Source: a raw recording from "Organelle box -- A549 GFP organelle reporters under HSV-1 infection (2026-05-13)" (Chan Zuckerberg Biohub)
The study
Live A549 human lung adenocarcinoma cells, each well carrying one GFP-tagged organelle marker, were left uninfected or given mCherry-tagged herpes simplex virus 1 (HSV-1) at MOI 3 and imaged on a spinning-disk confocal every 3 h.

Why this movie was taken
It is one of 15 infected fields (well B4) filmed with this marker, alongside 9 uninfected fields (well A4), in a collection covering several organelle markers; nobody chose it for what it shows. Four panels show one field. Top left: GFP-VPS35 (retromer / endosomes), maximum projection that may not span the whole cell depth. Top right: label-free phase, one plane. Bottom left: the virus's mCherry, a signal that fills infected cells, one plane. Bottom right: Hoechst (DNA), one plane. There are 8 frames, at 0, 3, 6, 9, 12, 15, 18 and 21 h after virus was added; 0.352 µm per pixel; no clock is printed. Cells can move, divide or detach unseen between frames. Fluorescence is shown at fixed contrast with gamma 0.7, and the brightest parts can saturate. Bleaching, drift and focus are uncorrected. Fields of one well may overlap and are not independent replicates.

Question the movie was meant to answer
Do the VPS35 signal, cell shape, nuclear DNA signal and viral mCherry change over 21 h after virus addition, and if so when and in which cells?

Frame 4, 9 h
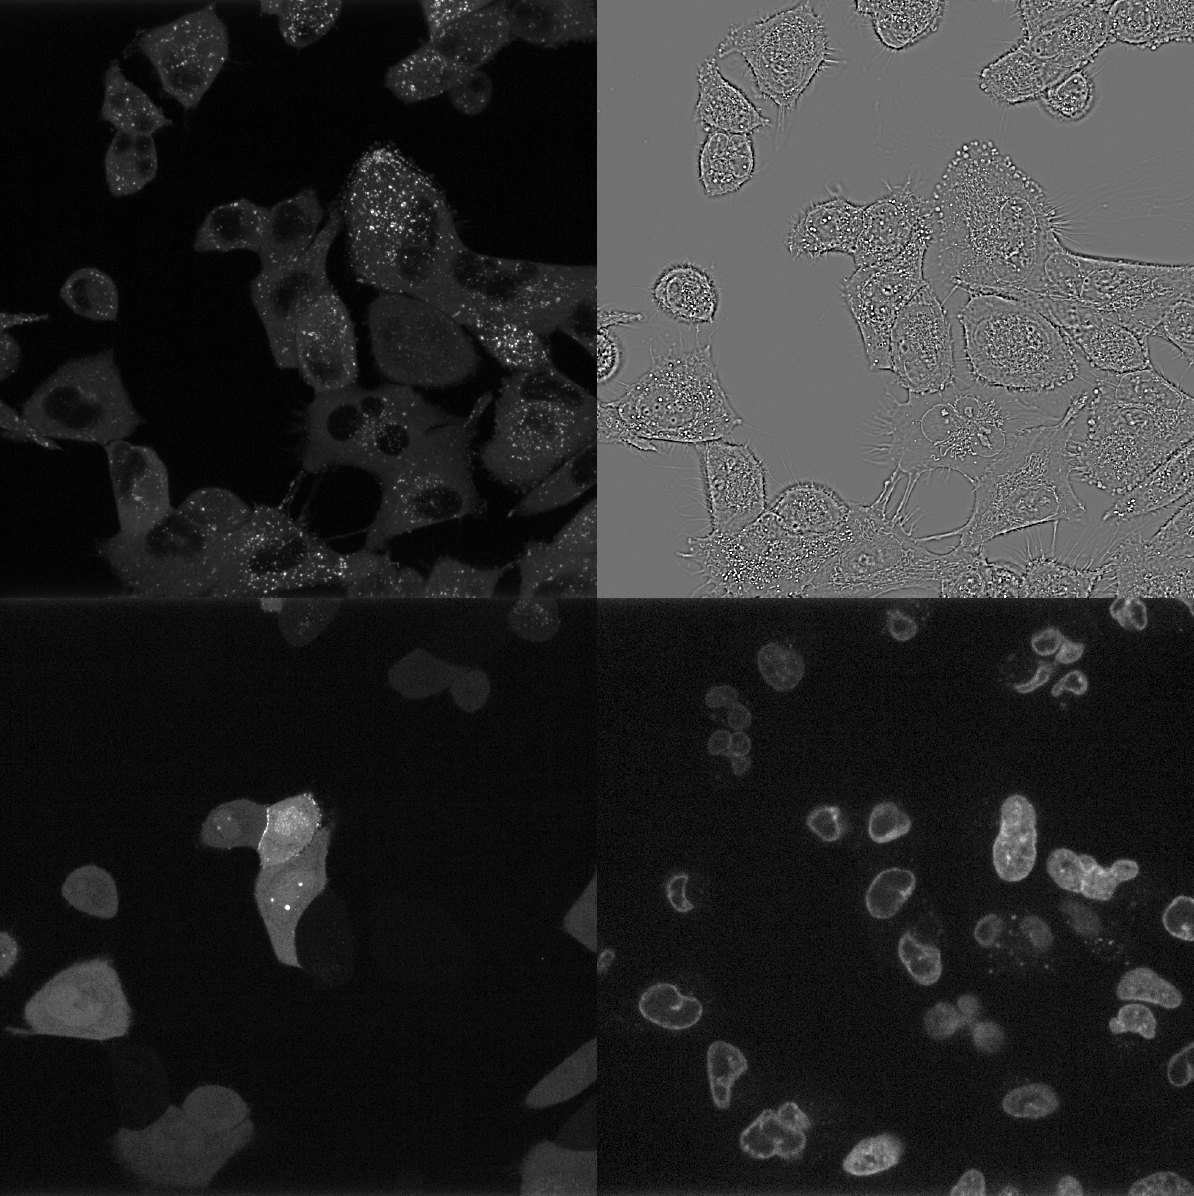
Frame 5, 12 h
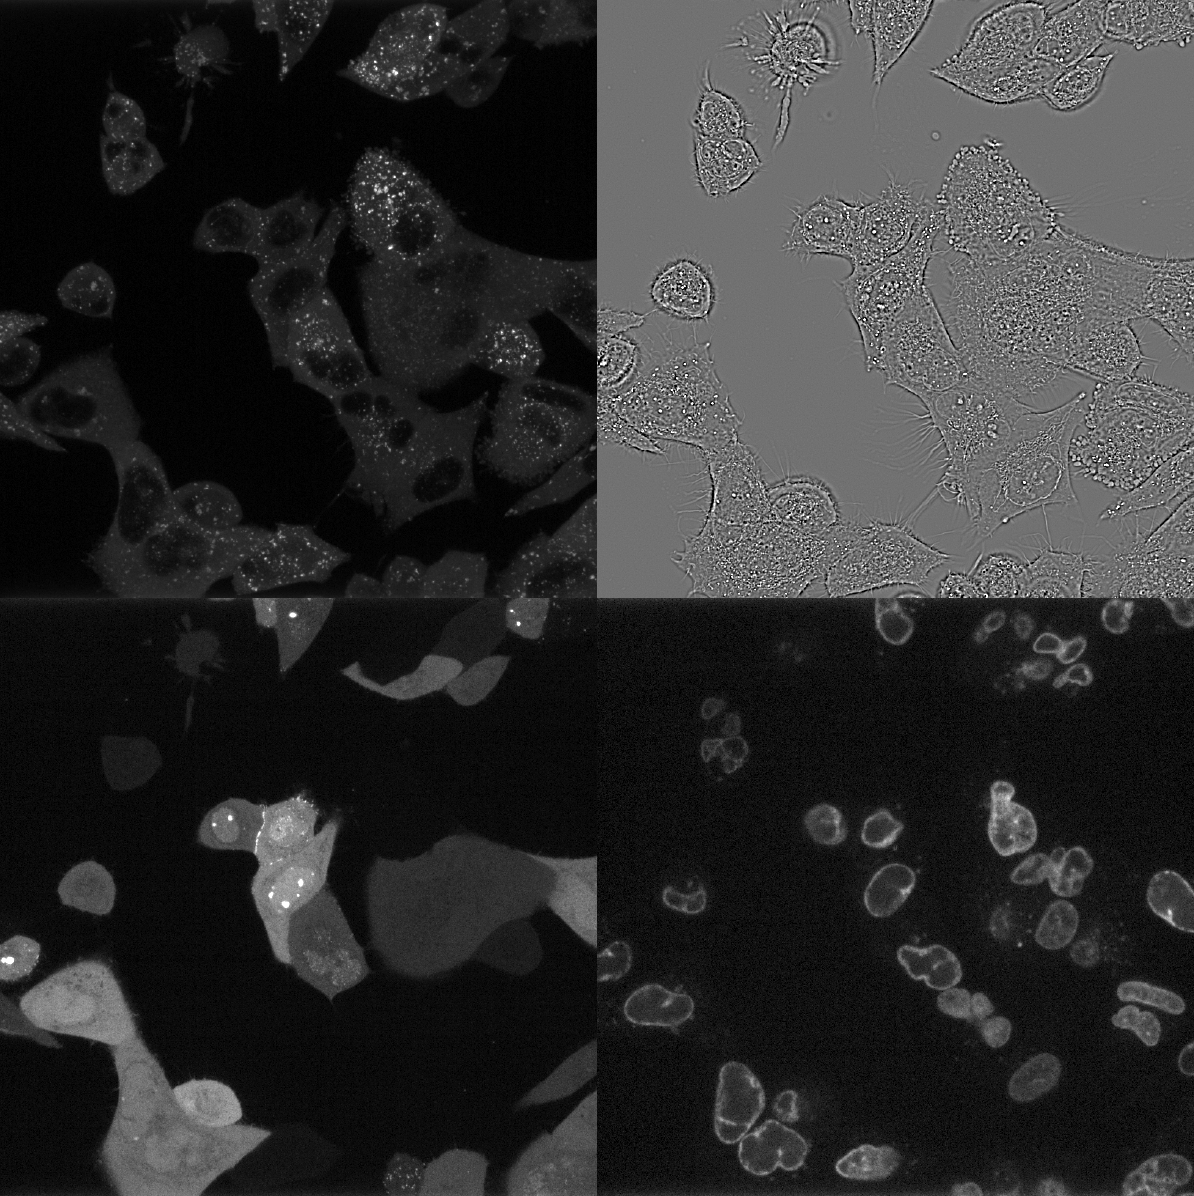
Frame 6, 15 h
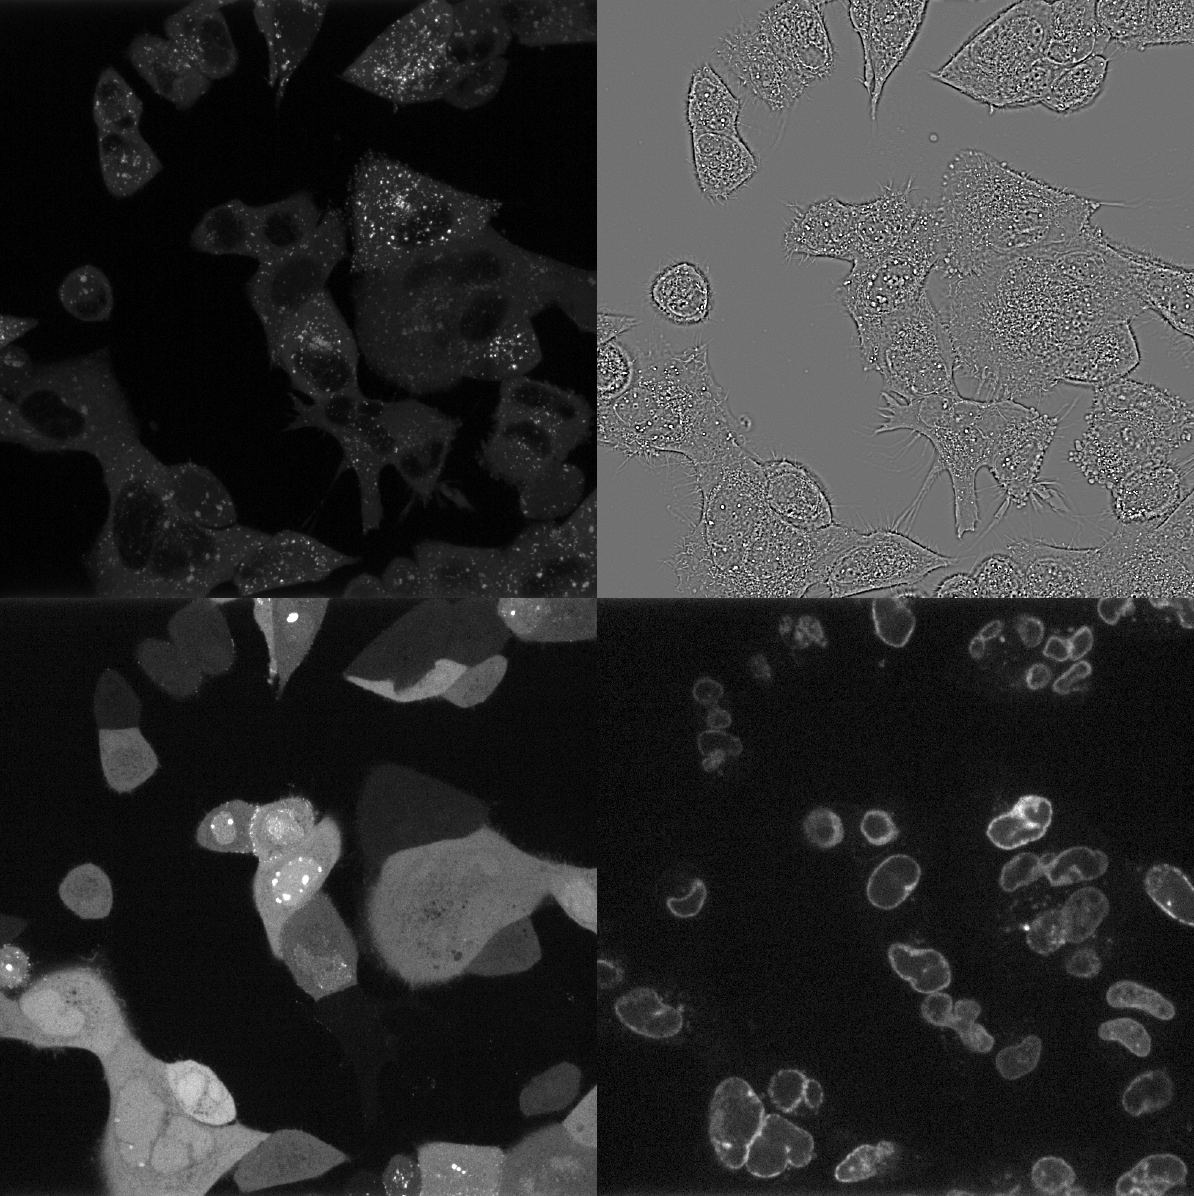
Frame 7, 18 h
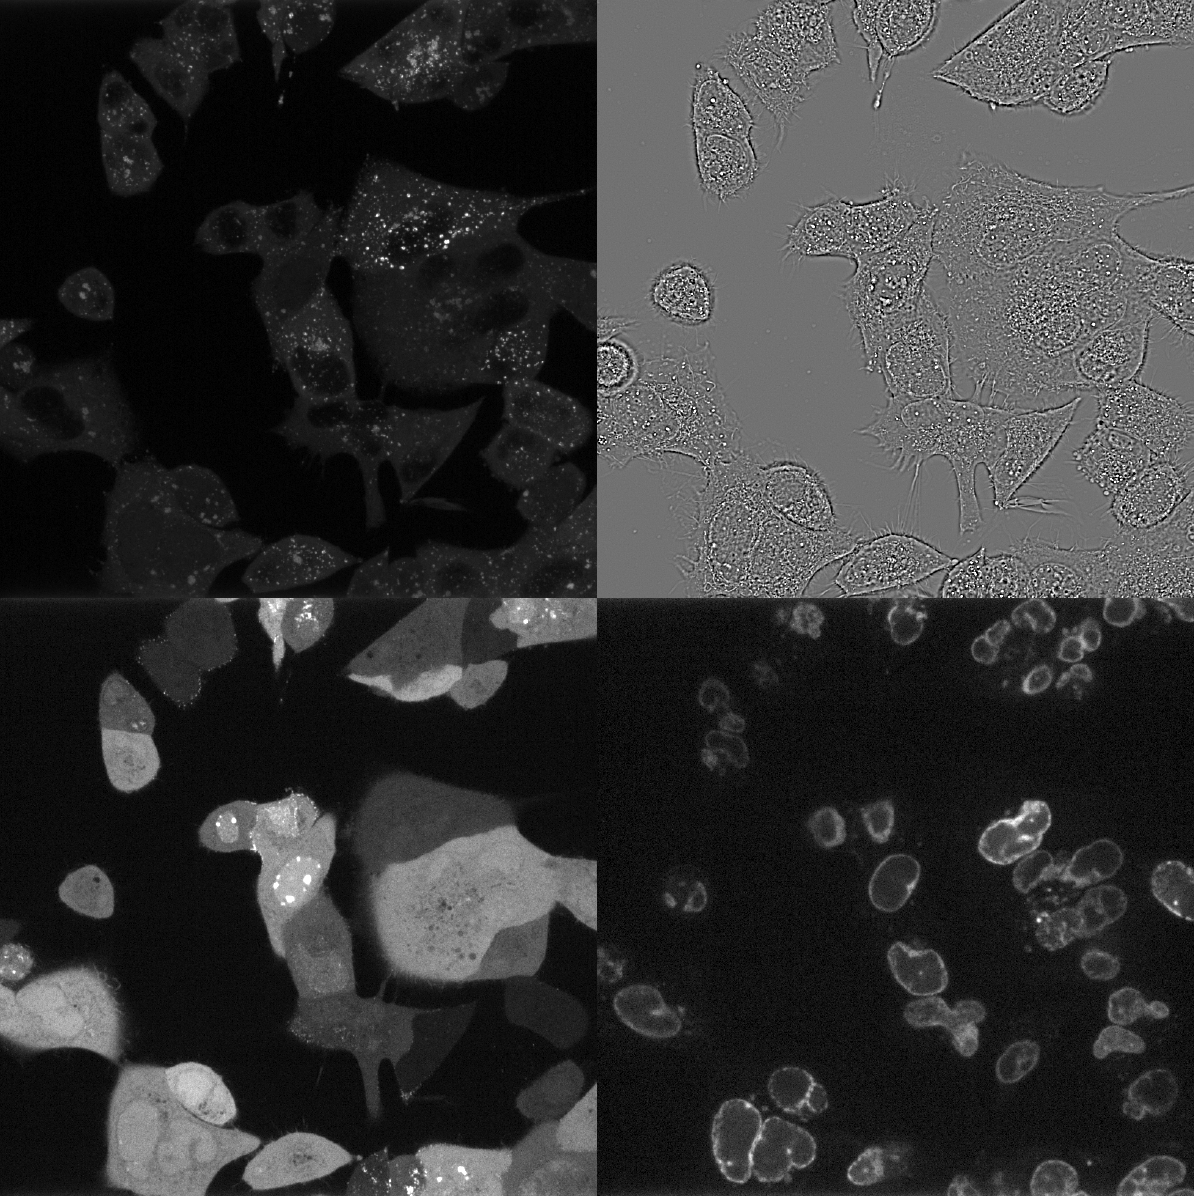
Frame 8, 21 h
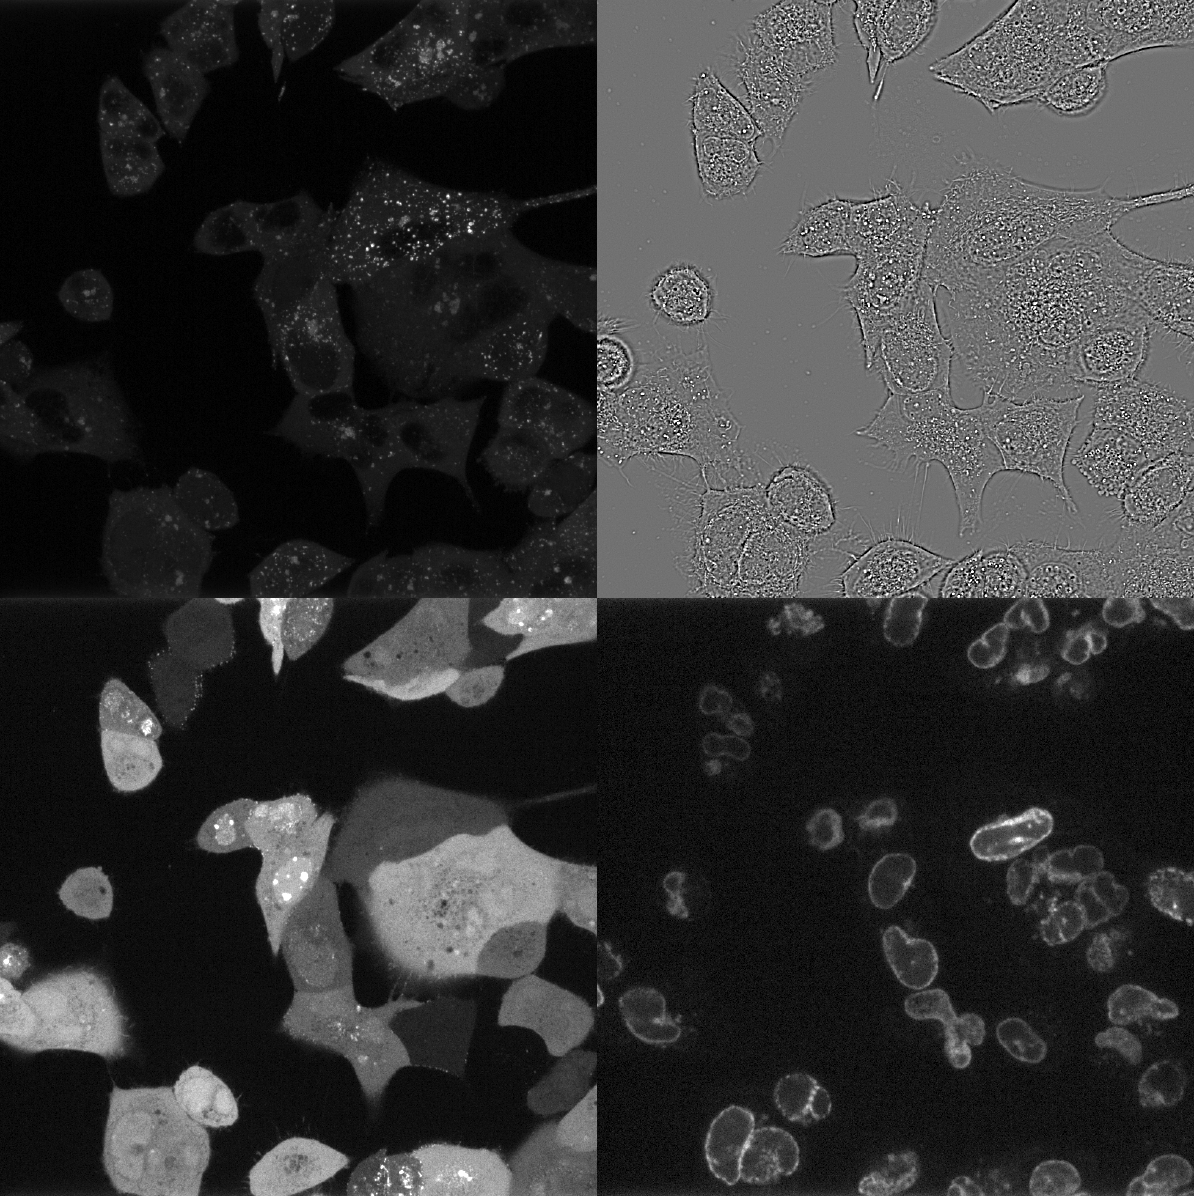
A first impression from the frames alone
Probable cell fusion that is selective for certain contacts. Seen: the two territories differed in mCherry and VPS35 haze at 9 h and were nearly level in both at 12 h, with several nuclei clustering inside one smoothly filled area. The strongly punctate cell and a small neighbour touch the same territory yet keep sharp mCherry steps through 21 h. Inference: local fusion, with some contacts refractory for at least 9 h. HSV-1 glycoproteins can drive fusion, but why one partner fuses and others do not is unexplained. The 3 h gap leaves overlap, or movement of a multinucleate cell into the area, possible.

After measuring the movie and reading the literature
Two herpes-infected cells merge; touching neighbours stay separate
In lung cancer cells infected with herpes simplex virus, two touching cells most likely merged into one multinucleate cell between 9 and 12 hours, while the other cells touching it stayed distinct; two similar mergers were found in four infected fields, but why so few contacts merge is untested.

Three tests the claim needs could not be run: membrane continuity, fusion background in uninfected cells (no mCherry there), and blocking of viral fusion proteins. What follows is fusion inferred from content mixing.

HSV-1 carries membrane-fusion machinery, yet published work calls cell fusion rare in its infections and frequent mainly with syncytial mutants or certain drugs. Here, at 9 h, a rounded central cell and its upper-right neighbour are separated by a phase boundary and a GFP-poor gap; mCherry is 4.8 and 0.2. At 12 h the border is gone in all three channels, and the two former territories read 72.9 and 78.3. They stay within 4-7% in 4 of 4 later frames while the signal rises about six-fold. VPS35 haze levels from 48 against 77 to 51 against 52, and the neighbour's puncta fall from 8.0 to 3.0 per 1000 pixels. Its lobed nucleus and outline remain in place, so it was not simply overrun. A step measure that reads at least 1.15 log2 at the top and small-cell borders reads at most 0.19 across the old border at 12 h.

Some results cut the other way. GFP haze drifts apart again, to 29 against 38 at 21 h. A bright right-hand cell matched the merged cytoplasm at 15 h and then separated, and another pair matched only at 9 h. One-frame equality can therefore be chance; persistence plus loss of borders carries the case. mCherry is a single plane, so projection did not create it, though the 3 h gap leaves overlap possible. I put fusion at about 88%.

There are three clear events in four infected fields: this one, a second in the same movie (lower left, 9-12 h) and one in B_4_4 (12-15 h). Two fields gave none. All come from one well.

The phrase 'selective for certain contacts' is half supported. Around this territory 1 of 4 followed contacts merged and 3 did not; that is seen. That the others are refractory is untested, and rare chance fusion suffices. In 3 of 3 events the dimmer partner was barely expressing mCherry, and none was clear among 398 tracked contact-intervals with both cells brighter, but such fusions are harder to recognise and the screen's sensitivity is unproven. Loss of surface nectin1, undetectable by 8 h in infected keratinocytes, could contribute; the near-dark top cell that did not fuse argues against it as a full account.

The nearest paper opened is PMC5962101, with endpoint syncytia assays in Vero and BHK cells. What is left is live, timed instances in A549: a new case of a known kind.

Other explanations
1. Two separate cells whose expression converged by chance, about 5%. For: the right-hand cell and a lower-left cell each matched in one frame without fusing; 12 of 90 detected contacts at 12 h were within 0.3 log2. Against: four-frame match, simultaneous loss of borders, puncta and haze change.
2. One cell sliding over or under the other, about 5%. For: GFP is a projection, the central cell re-spreads in the 3 h gap, later GFP haze differs somewhat. Against: neighbour's outline, arm and nucleus stay put; the whole arm has the shared mCherry level in one plane.
3. Pre-existing multinucleate cell moving in, or failed division, about 2%. For: multinucleate cells are common. Against: both partners visible as separate territories at 6 and 9 h.
4. Display, saturation or projection artefact, under 1%. mCherry is one plane, not projected or averaged over time; merged area reads 450-490 of 1000; nearby borders are sharp in the same frames.
Why other contacts stay unfused: (a) rare and stochastic; (b) receptor loss in cells already making gD; (c) poor apposition. Not separated. Against (b): the top cell, near zero at 12 h, never fused.

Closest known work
Nearest: PMC5962101 (opened): cell fusion rarely occurs in HSV-1 infection; wild-type virus forms syncytia with salubrinal; gB, gK, UL20, UL24 mutants are syncytial; gBsyn prefers uninfected neighbours. Same: HSV-1 fusion by about 12 h, MOI 3 in part. Differs: the syncytia data read are Vero/BHK, endpoint assays. Left as new: live, contact-by-contact instances in A549 with times and pre-fusion mCherry levels.
PMC13556964 (opened): review; clinical isolates rarely syncytial. No such live record in the passages read.
PMC10675736 (opened): syncytial ratios of HSV-1 strains; A549 listed among cells, the assay passage read used Vero.
PMC10950026 (opened): surface nectin1 undetectable by 8 h in infected keratinocytes, needs new gD. Same: possible reason for unfused contacts. Differs: superinfection, not fusion.
PMC12499918 (opened): syncytial gK, gB, gD variants on passage in Vero.
PMC10892784 (opened): hyperfusogenic gB of strain ANG.
PMC11164381 (opened): nectin-1 decreased on infected skin cells.
PMC4810564, PMC9241892 (not opened; abstracts): superinfection exclusion.

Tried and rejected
MCherry equality in one frame as proof of fusion: rejected. Polygon GFP haze: rejected for nuclear shadows, replaced by nucleus-free patches, which agree at 12 h but drift later. Territory segmentation as a chance-match estimate: it misses invisible borders by construction. Automated merge screen: 36 flags in 414 contact-intervals, mostly segmentation errors or crossing levels; it pointed to event ii only through a wrong cell pair, missed i (neighbour invisible at 9 h) and missed iii (partner too dim), so it gives no fusion rate. The upper-left cell near event ii looked continuous with it at 12-15 h but separated at 18-21 h, so not counted. Controls: no mCherry and confluent, weak negative.

